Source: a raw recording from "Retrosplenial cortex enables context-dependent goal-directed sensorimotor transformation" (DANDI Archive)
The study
Thirsty head-fixed mice learn to lick for water within 1 s of a 3 ms single-whisker deflection, but only in one of two background noises, which alternate every 20 trials. Licking after a 10 ms tone is always rewarded. The authors ask how context changes cortical activity from sensation to movement.

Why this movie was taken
It is one of many recordings, not chosen for its content, so it may be uneventful. Awake female mouse PB177, left dorsal cortex through the cleared skull, widefield; jRGECO1a (mouse line inferred), brighter means more neuronal population calcium. Single cells are not resolved; blood volume and movement also alter brightness. One dF/F panel, each pixel's 25th percentile subtracted, black -2.2%, white +9.0%; no haemodynamic, motion or bleaching correction. Anterior right, lateral up, midline at bottom; top right corner is outside the brain. 200 frames, 0-29.85 s, 15 raw frames averaged (0.15 s each); 27.8 µm pixels, enlarged 2x. Brown noise (whisker rewarded): whisker 2.9 s, lick ~3.2 s, water; no-stimulus trial 11.6 s, no lick response; tone 19.9 s, lick ~20.4 s, water; whisker 29.3 s, lick ~29.8 s, water, just before the end. Other movements are not listed. Approximate positions (x from left, y from top, %): whisker S1 (36,42), whisker S2 (34,26), auditory (26,18), tongue/jaw S1 (61,41), tongue/jaw M1 (74,52), anterolateral motor (80,66), whisker M1/M2 (70,81), retrosplenial (43,90).

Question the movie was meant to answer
Does cortical fluorescence change around whisker, tone and no-stimulus trials and licks, and if so where and when?

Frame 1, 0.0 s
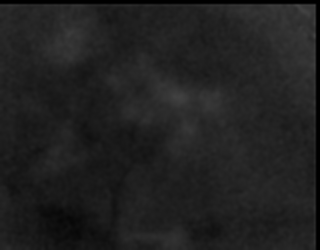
The dorsal cortex of this awake, thirsty mouse has to turn a brief whisker deflection or a tone into a decision to lick. From other work, whisker input reaches whisker S1 through brainstem and thalamus and spreads within tens of milliseconds to S2 and whisker motor cortex. Tones drive auditory cortex, while anterolateral motor cortex helps plan licks and tongue/jaw areas take part in executing them. Brown noise marks the context in which the whisker pays, so the same deflection should be worth acting on. jRGECO1a reports pooled calcium in spiking neurons and their local processes; at 0.15 s per frame, the sequence from sensation to movement will be partly merged, and uncorrected blood volume can add slower changes.

About 3 s before the whisker stimulus, the cortex is fairly quiet: most areas sit near or slightly below their own low baseline, with no strong regional activation. Populations around tongue/jaw S1 and toward whisker S1 are marginally more active, as is a patch near auditory cortex, while posterior medial cortex is lowest. This weak patchiness is probably spontaneous activity, perhaps with small orofacial movements or continuing noise input, but one frame cannot separate these from residual haemodynamic signal.

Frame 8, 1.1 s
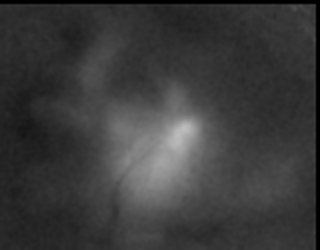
A strong burst of activity, about 1.8 s before the whisker stimulus, sweeps through somatosensory cortex, so it is not a response to that stimulus. Probable snout S1, between the whisker and tongue/jaw references, brightens first, to about 1.6% by 0.5 s, and the anterior part of whisker S1 follows, near 2% at 0.8-0.9 s. Within the next 0.15 s, calcium rises steeply in cortex medial to whisker and tongue/jaw S1, peaking near 6% dF/F. By its position this is probably forelimb S1, with hindlimb or trunk S1 extending toward the midline. A weaker strip rises near S2 and auditory cortex, and frontal motor cortex rises only faintly.

One explanation is an unlisted limb or postural movement, perhaps preceded by whisking or snout movement, whose touch and proprioceptive input reaches S1 through thalamus. A spontaneous wave travelling through connected sensory areas is also possible; without video neither can be excluded. The abrupt, regional onset favours neuronal calcium over the slower blood-volume changes.

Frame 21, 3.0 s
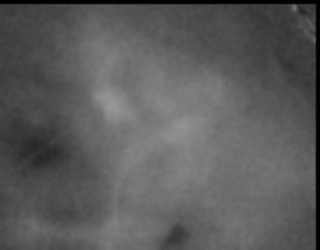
The whisker deflection at 2.9 s has now recruited whisker S1: within about 0.1-0.25 s calcium there rises from 1% to about 4%, probably thalamic input amplified by local recurrent excitation. Only about 1.3% of this stands above the surrounding cortex, because a diffuse rise of about 2% accompanies it toward S2, across tongue/jaw and limb S1 and into frontal motor cortex. As this precedes the registered lick at about 3.2 s, the spread could include lick preparation and early jaw or tongue movement. However, a similar brightening along the midline vein, with sharper contrast at the tissue edge, suggests that motion or blood adds to the diffuse part. Presumed visual cortex stays low, having dimmed by 2.6 s, before the stimulus.

Earlier, the limb S1 burst shifted posteromedially by 1.4 s, probably toward hindlimb representation, and subsided by 2.1 s. A weaker burst over the same territory at 2.4 s, near 4%, had faded to about 1% by 2.85 s. This recurrence fits repeated limb movements, or spontaneous events, and differs in location from the whisker response.

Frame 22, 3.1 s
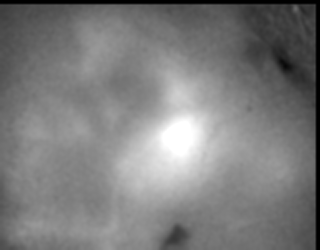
Cortical activity has moved from the whisker response into a movement-related state: this frame averages about 0.25-0.4 s after the deflection and includes the registered lick at about 3.2 s. The strongest calcium rise lies anteromedial to whisker S1, probably in forelimb S1, where the signal climbs from about 4% to beyond the 9% display limit in one step. It extends laterally into orofacial S1, which doubles to about 6%, and posteromedially into presumed hindlimb or trunk S1. Touch and proprioceptive feedback from limbs and body moving with the lick would explain this, as the pre-stimulus bursts occupied similar territory.

Whisker S1 holds near 4% but no longer stands out, because the cortex around it has brightened too; the end of its own response cannot be read from this frame. Frontal cortex near the anterolateral motor area brightens moderately, as expected for lick execution, but cannot be ordered relative to the sensory rise here. Even presumed visual cortex rises by about 3%, fitting brain-wide movement or arousal signals, though brain motion, suggested by darkening at the frontal edge, may contribute.

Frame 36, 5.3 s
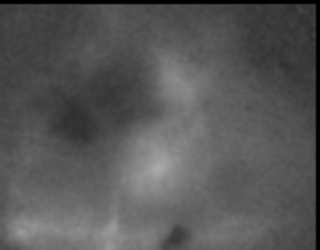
After the lick, activity passes from limb S1 to an orofacial patch and posterior cortex, probably as the mouse drinks. Forelimb S1 declines gradually, from about 9% at 3.3 s to 7% at 3.5 s, while the hindlimb part peaks near 7.7% at 3.6 s; both fall to about 3% by 4.2 s. A compact patch just posterolateral to the tongue/jaw S1 reference stays at 5-7% until about 4.5 s, then fades by 5.0 s. Repeated tongue and jaw contact would explain this: tissue outside the brain flickers over much the same period, although later licks are not listed.

Presumed visual cortex peaks near 6% around 3.3 s. The retrosplenial and midline signal peaks at 3.6-3.75 s together with a branching vein, so blood or motion probably contributes beside any arousal or reward signal. At 3.6 s the posterior-lateral edge goes black and recovers by the next frame, an object or shadow, perhaps the ear, rather than silenced neurons.

The whisker S1 region becomes dimmer than limb and orofacial S1, through local inhibition, less drive or extra blood absorbing light. Around 5.0 s limb S1 bursts again, to about 7.5% in its hindlimb part, with no listed stimulus nearby; as it fades, the orofacial patch brightens briefly at 5.3 s.

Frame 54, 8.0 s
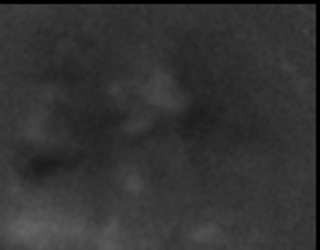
The cortex goes from patchy, post-lick activity to a quiet state, interrupted by one posterior burst. Limb S1 is quiet by 5.7 s, so its 5.0 s burst was brief. Between 5.5 and 6.0 s a region from lateral whisker S1 to the former drinking patch dips to almost -1%, perhaps because orofacial neurons lose sensory drive or enter a post-burst down state. Presumed visual cortex then activates, first at its anterior border with parietal association cortex near 6.2 s. By 6.3-6.6 s the focus is broader and more posterior, reaching about 4.5%, and it falls to about 2% by 7.05 s. With no listed stimulus, this could be a spontaneous wave, an arousal or eye-movement signal, or unlisted visual input. Its speed and regional limits favour neuronal calcium.

The midline and its draining vein stay bright much longer: the vein is still near 3% at 7.5 s and 1.3% at 8.0 s, after a small rebound with the posterior burst. This vessel-shaped decay over seconds supports a blood or motion explanation for much of the earlier retrosplenial rise. By 8.0 s most areas are near their low baseline, with only faint, shifting patches anterior to whisker S1, perhaps minor orofacial movement or spontaneous firing.

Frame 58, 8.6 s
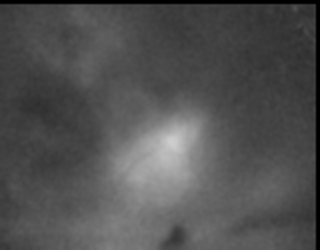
The somatosensory cortex breaks its quiet with another face-to-limb sequence, about 3 s before the no-stimulus trial and with no listed trigger. Populations between the whisker and tongue/jaw S1 references activate first at 8.1 s, probably in the anterior whisker or snout representation, and reach about 3% by 8.2 s, when a patch near auditory cortex and S2 joins them. By 8.4 s the face focus is fading as activity spreads medially. Probable forelimb S1 then climbs to nearly 7% by 8.6 s, with a weaker extension toward hindlimb or trunk S1; frontal cortex rises only faintly.

This order repeats the 0.5-1.1 s burst, fitting whisking or facial movement followed by limb or postural movement, with sensory feedback reaching S1. Tissue outside the brain begins to flicker slightly at 8.4 s, with the limb rise, hinting at real movement. A spontaneous wave through linked body maps remains an alternative.

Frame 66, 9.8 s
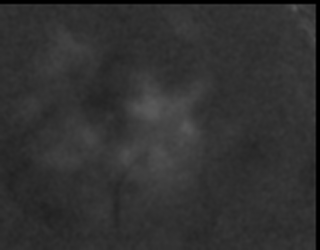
Limb S1 completes its burst as a forelimb-to-hindlimb sequence, then falls nearly silent. Calcium in probable forelimb S1 reaches the 9% display limit at 8.7-8.9 s. By 9.0-9.2 s the strongest activity lies posteromedially, probably in hindlimb S1, repeating the shift seen after the 1.1 s burst. A whole-body postural adjustment with successive limb feedback would explain this, as would a spontaneous wave crossing the body map. The drop from 9.2 to 9.6 s suggests firing stopped abruptly, with indicator decay setting much of the fall.

A strip near S2 and auditory cortex stays active until about 9.3 s. At the same time a narrow band posterior to whisker S1 brightens, probably at the parietal-visual border, perhaps relaying body-movement signals. Weak flicker of tissue outside the brain runs through the burst and eases as it ends, supporting a movement link. A curved vessel beside limb S1 stands out darkly at 9.6 s, possibly from activity-driven blood inflow, though slight motion could also expose it. By 9.8 s only weak patches remain, mainly anterior to whisker S1.

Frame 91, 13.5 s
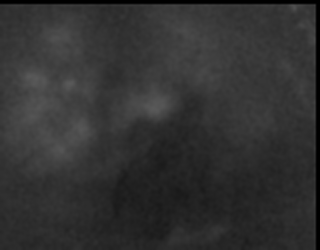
With no stimulus, the cortex shows no focal whisker S1 rise after the 11.6 s trial onset, in contrast to the response after 2.9 s, which supports that earlier response being sensory. Before the trial, limb S1 fires a small burst of about 3% at 10.2 s, with the strip near S2, and a weaker one of about 2% at 11.4 s.

Local populations also appear to fall silent in turn: medial posterior cortex near retrosplenial at 10.9 s, probable anterior whisker or snout S1 at 11.6-11.7 s, then presumed visual cortex from 12.3 to 12.6 s, where signal drops below -2.2%. These brief, rounded dips are probably spontaneous local down states, when neurons lose recurrent drive, although active inhibition or blood absorption could contribute. The visual dip spreads at 12.45 s and fills in as limb S1 begins to fire at 12.6 s, perhaps because movement or arousal restarts it.

That limb burst peaks at about 3-3.5% at 12.8-12.9 s without a lick response, so its bursts do not require licking. Limb S1 then falls below its surroundings by 13.5 s, perhaps from post-burst suppression, while visual cortex is mildly active again. The curved vessel brightens by 10.9 s and later darkens, pointing to blood or motion.

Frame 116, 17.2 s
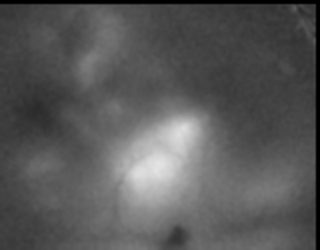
Limb S1 fires twice more without any listed stimulus, and the second burst, about 2.7 s before the tone, is one of the largest so far outside a lick. Calcium reaches about 4% at 14.7 s, is gone by 15.1 s, then starts at 17.1 s and climbs to nearly 8% by 17.2 s. Probable forelimb and hindlimb foci are now co-active, so any spread between them is unresolved here. The strip near S2 and auditory cortex joins both bursts, and medial frontal motor cortex brightens more with the larger one. This recurring network fits body movement with sensory feedback, and tissue outside the brain flickers with the larger burst; spontaneous waves remain possible.

Between the bursts, presumed visual cortex dips at 14.9-15.0 s, as the first one ends, then becomes mildly active until about 16 s and dips again just before the second. Medial posterior cortex near retrosplenial drops to between -1.5 and -2% at 14.9-15.0 and again at 15.3 s, probably brief local down states. Orofacial S1 near the tongue/jaw reference brightens to about 2.5% at 15.8 s without a limb burst. Weak patches around whisker and snout S1 at 16.6 s precede the larger burst, consistent with the earlier face-to-limb order.

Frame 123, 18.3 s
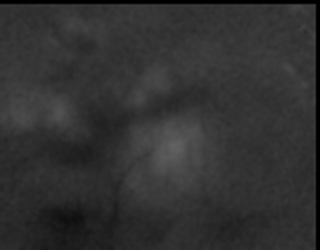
Limb S1 drives its burst to a maximum and then shuts down, leaving the cortex quiet about 1.6 s before the tone. Probable hindlimb S1 is stronger at 17.4 s, forelimb S1 gains at 17.6 s, and by 17.7 s patches of both exceed the 9% limit, the forelimb part remaining strongest at 17.85 s. This reverses the forelimb-to-hindlimb shift of the 8.6 s burst. The order is therefore not fixed, which fits varying limb movements with sensory feedback better than one stereotyped wave, though spontaneous activity could also vary.

From 17.6 s activity also extends laterally into probable orofacial S1, reaching about 5.6% at 17.7-17.9 s, while frontal cortex brightens diffusely. Sharp dark features at the frontal edge point to brain motion, so part of the diffuse rise may be artefact. Calcium in limb S1 falls to about 3% by 18.1 s and 1.5% by 18.3 s, probably indicator decay after firing stops. Presumed visual cortex becomes weakly active as medial posterior cortex drops below baseline, perhaps another local down state.

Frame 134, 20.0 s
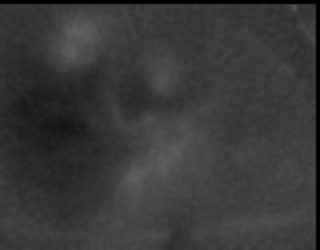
The tone at 19.9 s is followed at once by a local rise in auditory cortex. A weak patch there, about 0.6%, is present from 19.2 to 19.65 s, perhaps from spontaneous firing or the ongoing noise, but it fades to baseline by 19.8 s. By 20.0 s, in the first frame after the tone, the area returns broader and brighter at about 1.5%, and stands further above its surroundings than at any earlier time. This fits rapid thalamic input, although the earlier patch and a single trial keep the evidence modest. Whisker S1 shows no comparable focal rise, unlike after the whisker deflection.

Probable hindlimb-to-forelimb S1 and a snout or orofacial patch also rise slightly by 20.0 s, before the registered lick at about 20.4 s, which could reflect early movement feedback; frontal cortex rises only diffusely. Presumed visual cortex is broadly low at 20.0 s, as it already was at 19.8 s, before the tone.

In the quiet before the tone, brief dips visit orofacial S1 at 18.6 s, presumed visual cortex repeatedly from 18.6 to 19.4 s, and retrosplenial cortex at 19.4 s, probably more local down states.

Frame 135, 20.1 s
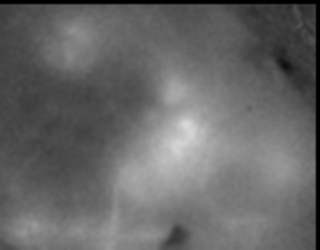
The cortex enters a movement-related state before the lick is registered: this frame ends about 0.15 s before the lick at about 20.4 s. Calcium in probable forelimb S1 jumps from about 1% to 7%, exceeding the rise in hindlimb S1, while the orofacial focus reaches about 4.5% near the tongue/jaw S1 reference. The mouse has probably begun bracing and opening its jaw, with early feedback reaching S1, so tongue contact with the spout is not needed to explain the burst.

Frontal cortex at and anterior to the anterolateral motor reference reaches about 4%, consistent with lick planning or initiation, but it rises within the same frame as S1. Sharp darkening at the frontal edge indicates brain motion, which may add to the diffuse component.

Auditory cortex gains about 2%, to 3.4%. Presumed visual cortex gains as much, so this step is largely shared, but auditory cortex still stands about 0.9% above its surroundings, keeping the local tone response visible. Whisker S1 still shows no focal rise, whereas posterior retrosplenial cortex joins the broader activation.

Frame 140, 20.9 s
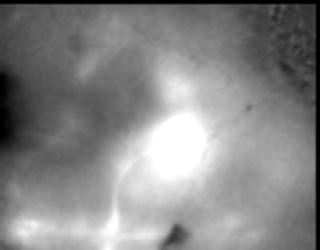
The cortex passes from the licking burst into a second, stronger limb burst after the lick. Up to lick registration, activity builds in orofacial and limb S1, peaking together near 8% around 20.4 s as frontal cortex brightens, which fits jaw, tongue and bracing feedback. Auditory cortex dims at 20.3 s, then rises again at 20.4 s with a narrow strip toward S2. This late rise could reflect spout or water-delivery sounds, or movement, rather than the tone itself.

The burst ebbs slightly at 20.6 s, then probable forelimb S1 surges far past the 9% limit by 20.9 s, the largest limb event so far, on top of orofacial and hindlimb signals that remain high at 7-8%. A strong forepaw movement during continued licking or drinking would explain it. Motion is substantial: tissue outside the brain becomes textured, and, as after the first lick, the posterior-lateral edge darkens below -2.2% within one frame, more likely an ear or other object than silenced neurons. The vessel beside limb S1 and the midline vein also brighten, so blood or motion contributes. Whisker S1, near 2%, remains comparatively dim.

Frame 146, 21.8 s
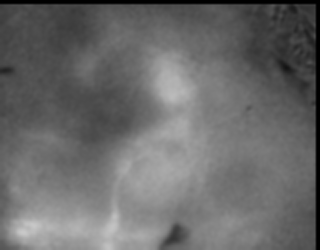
After the tone-trial lick, activity again passes from limb S1 to a persistent orofacial patch, probably as the mouse drinks. The forelimb S1 surge shrinks below the display limit across most of its area by 21.0 s. A second focus, probably hindlimb S1, stands out by 21.1 s, and both brighten once more at 21.5 s before falling to about 4-5% by 21.8 s. Two pulses about 0.6 s apart fit repeated limb or postural adjustments, though spontaneous bursts remain possible.

The orofacial patch outlasts them and is the strongest cortical focus at 21.8 s, near 5-6%. It lies where the patch after the first lick did, strengthening the link to tongue and jaw contact during drinking. Whisker S1 again stays dim beside it, and frontal cortex fades.

The posterior-lateral darkness mostly vanishes within one frame, supporting occlusion over silencing. The midline vein stays bright while limb activity falls, as after the first lick, suggesting a slower blood or motion component.

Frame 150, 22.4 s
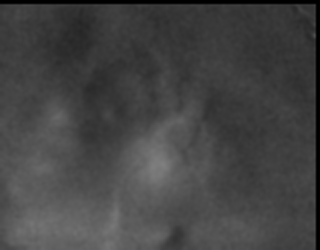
The cortex leaves its drinking state as the orofacial response stops slightly before limb S1 does. Calcium in the orofacial patch has been easing since 21.5 s, is near 5% at 21.9 s and 4% at 22.1 s, then drops to about 2% at 22.2 s and nearly vanishes by 22.4 s. A pause in tongue and jaw contact would remove this drive, with indicator decay setting part of the fall. Licks are not listed here, but tissue outside the brain stops flickering at 21.9 s, just before the patch collapses, which supports that reading. The strip near S2 and frontal cortex fade over the same steps.

Limb S1 outlasts the face, and its remaining activity, about 2.5%, contracts posteromedially, probably into hindlimb S1, as after earlier bursts. A weak patch posterior to whisker S1, near the parietal-visual border, appears at 22.2-22.4 s, while auditory cortex dims below its surroundings.

The midline vein falls from about 6% to 3% between 21.8 and 22.1 s and then more slowly. The fast part accompanies the whole cortex and the end of movement, so motion or scattered light from active tissue probably contributed; the slower part fits blood.

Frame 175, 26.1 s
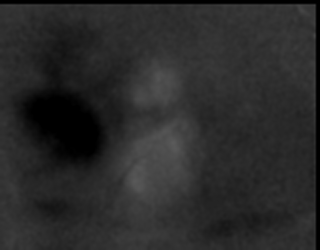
Once drinking-related activity ends, the cortex alternates between local silence and activation, with one small movement-like burst at the end. Probable orofacial S1, the strongest focus during drinking, falls to -2% or below from 22.7 s, perhaps because it has lost sensory drive or is in a post-burst down state, with blood absorption possible. The dip moves into probable anterior whisker or snout S1 by 23.9 s and is still there at 24.6 s. Presumed visual cortex meanwhile rises to about 3% at 23.6 s, eases, and reaches 3% again around 25.2 s; with no listed stimulus, this fits a spontaneous up state, arousal or eye movement. Small foci around whisker S1 at 24.9 s may reflect separate barrel-column groups, perhaps from whisking.

At 25.8 s limb S1 bursts to about 4-5% together with an orofacial patch near 2.6%, and the frontal edge darkens, fitting a brief body and face movement. As it decays, presumed visual cortex switches from active to below -2.2% within about 0.3 s, in a compact oval at 26.1 s. Its rounded, interior shape argues against vessels or edge occlusion, so a local down state following the burst is likely. The midline vein fades only gradually, so a slow blood component probably remains.

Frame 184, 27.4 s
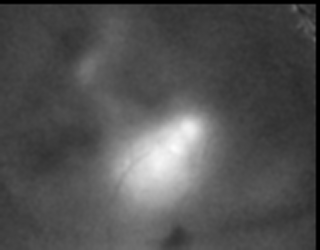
Presumed visual cortex stays in a deepening, widening silence, then recovers as limb S1 bursts. Its rounded area below -2.2% grows about 2.5-fold between 26.1 and 26.85 s, shrinks at 27.0-27.15 s, and the region is back above baseline by 27.4 s. Neurons losing recurrent drive probably recruit neighbours into the same down state, until arousal or movement-related input restarts firing. The shrinkage begins about 0.15 s before limb S1 rises, so a shared arousal signal fits better than input from limb S1 itself. The final recovery, within about 0.3 s, argues against blood absorption. The visual dip at 12.3-12.6 s also ended as limb S1 began to fire.

Limb S1 is quiet at 27.0 s, starts at 27.15 s, and reaches roughly 6-7% by 27.3 s and over 8% by 27.4 s, with probable forelimb and hindlimb parts rising together. An anterior whisker or snout patch, near 2% from 26.25 to 26.85 s, fades before this, loosely repeating the face-to-limb order. The strip near S2 returns, and weak flicker outside the brain appears by 27.4 s, fitting body movement, though a spontaneous event remains possible. The whisker stimulus is still about 1.9 s away.

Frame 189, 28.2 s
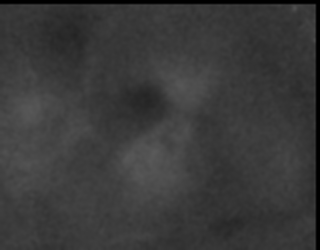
Limb S1 concentrates its burst in the probable forelimb area, then stops, leaving the cortex quiet about 1.1 s before the whisker stimulus. Calcium in forelimb S1 passes the 9% limit at 27.6-27.8 s while the probable hindlimb part eases to about 6%. Between 27.9 and 28.1 s both fall from about 6-7% to 3%, and by 28.2 s only about 1% remains, as expected when firing ends and the indicator decays.

Activity also extends laterally into orofacial or snout S1 from 27.6 s, peaking near 4% at 27.9-28.1 s and so outlasting the forelimb peak. This limb-to-face order reverses the earlier face-to-limb sequences, so the order is not fixed. Face movement following limb movement could explain it, perhaps grooming-like, though a spontaneous spread is possible. Darkening at the frontal edge peaks with the orofacial signal and fades as the burst ends, again suggesting motion.

Probable anterior whisker S1 then dips below its surroundings, as does cortex near auditory, perhaps local down states or post-burst inhibition. Presumed visual cortex remains weakly active.

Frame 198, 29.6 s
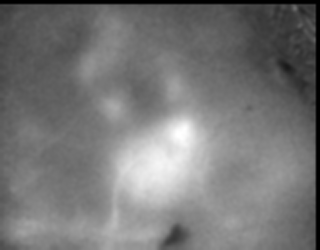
The second whisker deflection, at 29.3 s, moves a quiet cortex into a sensory and then movement-related state. Beforehand, limb and orofacial S1 are near baseline, with dips from 28.5 to 29.1 s and only presumed visual cortex weakly active. By 29.4 s a compact focus of about 3-4% stands out in whisker S1, as after 2.9 s, and by 29.6 s it reaches about 5%, nearly 2% above its surroundings. Its repeat on this flatter background, and its absence in the tone and no-stimulus trials, strengthens the sensory interpretation.

Limb S1 rises in the same frame, already to about 5%, then its forelimb part reaches the 9% limit by 29.6 s, still before the lick at about 29.8 s, so early bracing or limb movement with feedback probably drives it. A strip near S2 and auditory cortex, an orofacial patch and cortex near anterolateral motor also brighten. Whisker S1 remains distinct here, whereas at 3.1 s a broader rise masked it. Edge darkening and brighter vessels indicate motion, inflating the diffuse rise.

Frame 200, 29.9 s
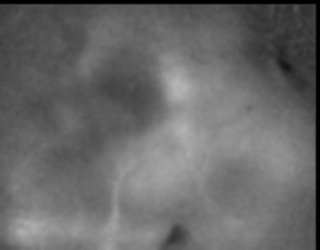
As the lick occurs at about 29.8 s, activity passes from limb S1 to orofacial S1, as it did after the earlier rewarded licks. Calcium in probable forelimb and hindlimb S1 begins falling by 29.7 s and drops to about 4.5-5% by 29.9 s, probably as bracing feedback ends. The orofacial patch instead rises to about 6% and nearly holds, fitting tongue and jaw contact, although the recording ends before drinking can be followed.

Whisker S1 falls from about 5% to 3% at 29.7 s, losing most of its compact focus, and to under 2% by 29.9 s, so the sensory response outlasts the deflection by only about 0.4 s. The whisker field, especially its lateral and anterior part, is then dimmer than limb and orofacial S1 but similar to auditory and presumed visual cortex; loss of drive could explain this, or local inhibition. The strip near S2 also fades. Frontal cortex near and anterior to anterolateral motor stays active around 3.5-4%, while a pocket just lateral to whisker M1/M2 is weaker, so the frontal signal is not uniform. Posterior retrosplenial cortex brightens slightly, but the bright veins leave blood or motion possible.

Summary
The cortex of this thirsty mouse alternated between quiet, patchy activity and brief bursts across the body map. Whisker deflections at 2.9 and 29.3 s recruited a compact whisker S1 focus of about 4-5%, of which 1.3-1.7% stood above its surroundings, probably thalamic input amplified locally. Within about 0.3 s activity spread to limb and orofacial S1 and, more diffusely, frontal cortex, as expected if sensation is passing into movement. The tone-trial lick at about 20.4 s brought a similar movement-related state without a whisker S1 focus. After the first two licks, an orofacial patch outlasted the main limb activity, until about 4.5 and 22.1 s, while tissue outside the brain flickered, fitting tongue and jaw contact while drinking.

Limb S1 also burst without listed stimuli, near 1.1, 2.4, 5.0, 8.6, 10.2, 12.9, 14.7, 17.5, 25.8 and 27.6 s, probably with unlisted body movements. Between bursts, visual, retrosplenial and snout areas dipped locally, probably down states. Motion and blood volume contributed to frontal, midline and vessel signals.

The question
Mostly yes, for where; less for when. Fluorescence clearly changes around whisker trials: whisker S1 brightens at 3.0 and 29.4 s, before the licks, with no comparable focus on the tone or no-stimulus trial. The focus recurred at all four deflections in a second recording of this mouse, and at unrewarded deflections without licks in another; a calcium-insensitive recording showed none. Around licks, limb S1, orofacial S1 and frontal cortex rise (3.1, 20.1-20.9, 29.6-29.9 s), starting before lick registration. Auditory cortex brightens at 20.0-20.1 s, standing 0.8-0.9% above its surroundings, its largest local excess in the clip, so a tone response is likely but rests on one trial here. The no-stimulus trial at 11.6 s shows only local dips, then a limb burst from 12.6 s. Frames of 0.15 s cannot order S1 against frontal cortex, and motion inflates the diffuse signals. With only brown noise and four trials, context effects cannot be judged.

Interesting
1. Limb S1 bursts recur outside trials, and the largest approach those around licks; forelimb-hindlimb order varies. They could be feedback from body movement or spontaneous events. I am confident of the recurrence, moderately of the movement explanation, as only the larger bursts come with clear flicker outside the brain. Limb video or EMG, plus silencing of limb afferents, would test it.

2. A rounded region of presumed visual cortex falls below -2.2% from about 26.1 to 27.2 s, just after a small limb burst, widens about 2.5-fold, then recovers as limb S1 bursts again. A shorter dip at 12.3-12.6 s also ended as limb S1 fired. These could be local down states ended by arousal; in other work, visual cortex depolarises at running onset and then hyperpolarises (PMC5883328). Similar dips occurred in another calcium-reporter mouse but not in the calcium-insensitive recording, so I am fairly confident they are not vessel or edge artefacts, but unsure of their cause. Local electrophysiology with pupil tracking would test it.

3. The whisker S1 region becomes dimmer than limb and orofacial S1 around and after licks (about 3.6-5, 20.3-21.9 and 29.9 s), while staying above its own baseline. This could be cross-area inhibition, lost drive or blood absorption; arousal hyperpolarises mouse barrel cortex in voltage imaging (PMC5883328). I am confident of the relative dimming, not its cause. Haemodynamic correction, then interneuron recordings during licking with and without whisker input, would separate these.

